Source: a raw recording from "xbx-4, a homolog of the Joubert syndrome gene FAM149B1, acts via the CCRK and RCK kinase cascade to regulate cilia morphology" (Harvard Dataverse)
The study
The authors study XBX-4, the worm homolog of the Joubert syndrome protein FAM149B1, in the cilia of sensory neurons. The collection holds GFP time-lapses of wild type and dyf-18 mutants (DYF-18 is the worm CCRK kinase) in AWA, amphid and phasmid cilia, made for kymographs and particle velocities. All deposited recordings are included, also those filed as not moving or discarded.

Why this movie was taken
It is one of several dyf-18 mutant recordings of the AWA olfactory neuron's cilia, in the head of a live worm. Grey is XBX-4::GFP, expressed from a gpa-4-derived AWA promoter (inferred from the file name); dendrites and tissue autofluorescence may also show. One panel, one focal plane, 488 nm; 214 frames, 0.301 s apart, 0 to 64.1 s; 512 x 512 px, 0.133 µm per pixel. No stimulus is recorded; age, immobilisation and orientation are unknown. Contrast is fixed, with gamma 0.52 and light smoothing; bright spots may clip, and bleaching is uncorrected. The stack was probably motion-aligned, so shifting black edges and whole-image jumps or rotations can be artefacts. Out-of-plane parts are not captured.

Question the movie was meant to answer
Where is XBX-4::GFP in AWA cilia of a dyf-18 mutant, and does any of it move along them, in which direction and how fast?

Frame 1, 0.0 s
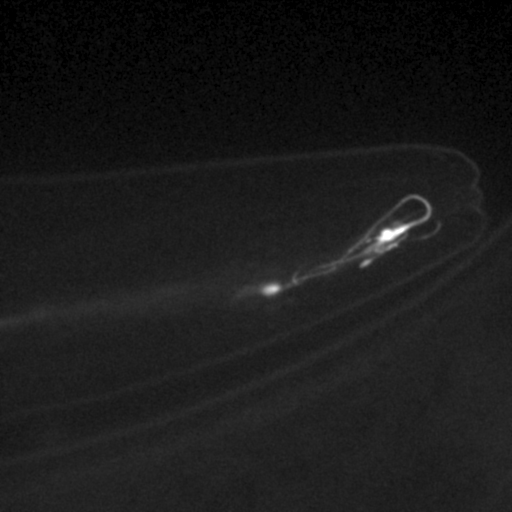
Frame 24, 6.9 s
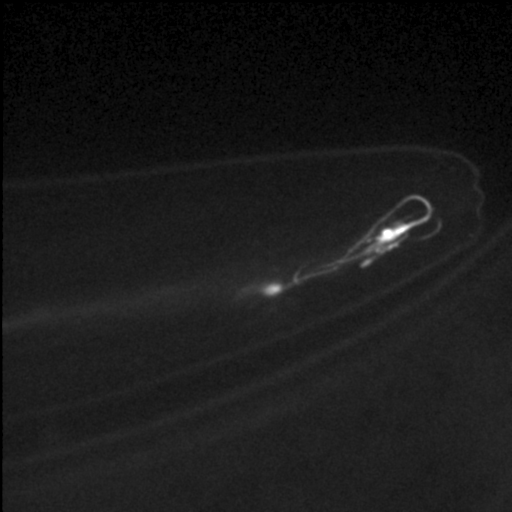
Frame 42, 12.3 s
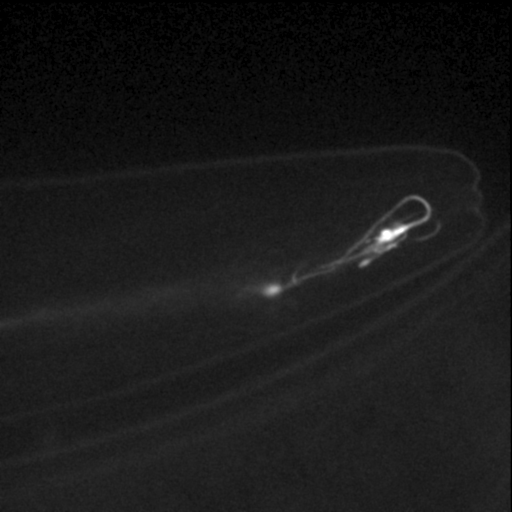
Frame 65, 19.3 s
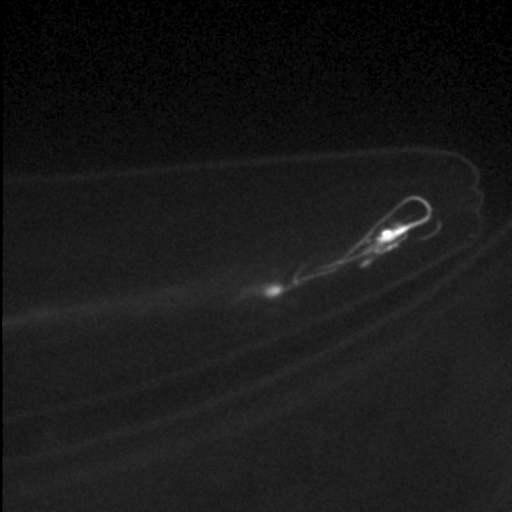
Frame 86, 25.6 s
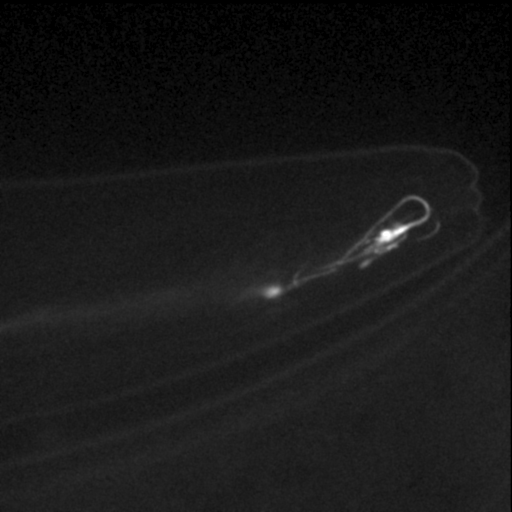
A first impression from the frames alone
XBX-4 pools far behind the nose where the blurred dendrite meets thin filaments: possible backward ciliary tip, displaced base or dendrite that stops short. Seen: the posterior spot persists for the whole minute almost 30 µm behind the nose. A tapering tail points backward from it, clearest at the start and again around 56-60 s. The blurred band fades out close to it, and only thin filaments are seen between it and the main mass; no dendrite-wide process reaches the mass in this plane. From the notes: a wild-type recording of this reporter fills the dendrite up to a swelling about as far from the nose as the mass. Inference: the mass may not be the base. The dendrite could end at the spot and send a long cilium forward, or a cilium based at the mass could have grown backward to end in a swollen tip. The readings give opposite base-to-tip directions, so any velocity sign depends on which holds. A dendrite running out of focus to the mass remains the simplest objection.

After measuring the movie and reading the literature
Ciliary protein gathers far behind the cilium base
In one mutant worm, a cilium protein collects in a bright swelling about 17 micrometres behind the likely cilium base of a smell neuron, apparently on thin fibres running backward; whether the mutation causes this was not tested.

What was not tested comes first. There is no z-stack and no marker for the transition zone, axoneme or membrane. The spot is one structure in one animal, seen in 1 of 4 dyf-18 movies and 0 of 2 wild type. Neither its identity nor any dependence on dyf-18 is shown.

What is seen is solid. XBX-4::GFP fills a bright mass 12.8 µm behind the nose and a second compact swelling 17.4 µm further back. Thin filaments, one with a Y-shaped branch, join the two regions and a tail runs about 5 µm behind. Averaging did not create this: the ridge from the loop to the spot is unbroken in single frame 1 as well, and residual drift is under a pixel. Projection is the real danger, because filaments at different depths, or from the two AWA neurons, can appear joined.

The first reader offered opposite polarities. The mass as base is favoured. The blurred band does not end at the swelling: its peak holds while its width grows from 2.0 to 5.2 µm, as a dendrite leaving focus would. At a focus step (frames 157/158) the swelling's peak nearly doubles and the tail brightens 25%, while the adjacent band changes 14% and keeps its width. So band and swelling differ in depth there. The mass also sits at a distance from the nose close to three other movies. One filament leaves the mass forward, turns and runs back to the bundle that leads to the swelling. A backward cilium or ectopic branch from the base is the best reading (about 55%).

Evidence against it: the dendrite was never resolved beyond the spot. Traffic shows no significant direction, and its weak lean is from spot to mass (p=0.055), the anterograde sense only if the base is displaced. Injected particles were recovered, but no real moving particles in other movies validated the measure. The tail continues behind the swelling, so it need not be a tip. One of two wild-type movies has a faint line beside its dendrite, so backward lines may be normal or come from the opposite neuron, the strongest rival.

Compact foci off the shaft occur in 3 of 3 other dyf-18 and 0 of 2 wild-type movies, too few, and too varied in form, to tie this swelling to genotype.

The source paper could not be opened. The nearest opened paper reports ectopic AWA-base branches in IFT mutants; what remains is an XBX-4-rich swelling far behind the mass in one dyf-18 worm. A z-stack with base, axoneme and membrane markers, counted against wild type, would decide it.

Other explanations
1. Displaced base, or dendrite stopping at the spot (about 14%). For: band and spot nearly coincide in projection; weak traffic lean from spot to mass (p=0.055). Against: depth mismatch, widening band, mass at an ordinary base distance, several thin filaments and a Y-branch in front.
2. Spot belongs to the opposite AWA, including a displaced base there (about 18%). For: both AWAs carry the reporter and can overlap in one plane; wt_085 shows a second dim set of cilia and a line beside the dendrite. Against: unbroken ridge to the bundle, which crossing filaments could also give. Not excluded.
3. Shed or glia-engulfed material (about 10%). For: isolated balls in 035 and 036; AWA vesicle export to sheath glia is published. Against: filament in front and tail behind.
4. Autofluorescence or imaging artefact (about 3%). Against: join to GFP-positive filaments, fixed position, no clipping, visible in single raw frames.

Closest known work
Nearest: PMC11593760 (opened): ectopic processes leave the periciliary membrane at the AWA base in IFT mutants or after long IFT loss and receive odorant receptors. Same: AWA, ectopic processes at the base. Left as new: an XBX-4-rich swelling about 17 µm behind the mass in one dyf-18 animal.
PMC9391949 (opened): AWA cilia in dyf-5 overexpression with dyf-18 and cdkl-1; caption marks 'dendritic branches'; text says dyf-18 or dyf-5 loss elongates cilia. No XBX-4 location or posterior swelling described.
PMC8492061 (opened): AWA and other amphid neurons export vesicles to sheath glia; AWA branches extend in bbs-8 and che-3.
PMC8500422 (abstract only): mutation of ICK, downstream of CCRK, gives bulged tips with IFT proteins; another system.
PMC13126320 (opened): xbx-4 behaviour; no localisation.

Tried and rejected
XBX-4 arriving at the spot: rejected, the main step is focus. Polarity from traffic: not settled; no significant direction (p=0.055), and the control is synthetic only. The same measure on shafts of 3 other movies gave no clear moving peak (036: 0.22 µm/s, asymmetry +0.04; wt_085 and 041: 0), so no real-particle positive control was obtained. Following the dendrite past the spot: a broad map suggested it, profiles could not separate it from filament halo. A check kymographs discarded (loop path short-circuited through the mass). Short arc not scored. Blob detection also flags bases and cuticle; foci were sorted by eye.

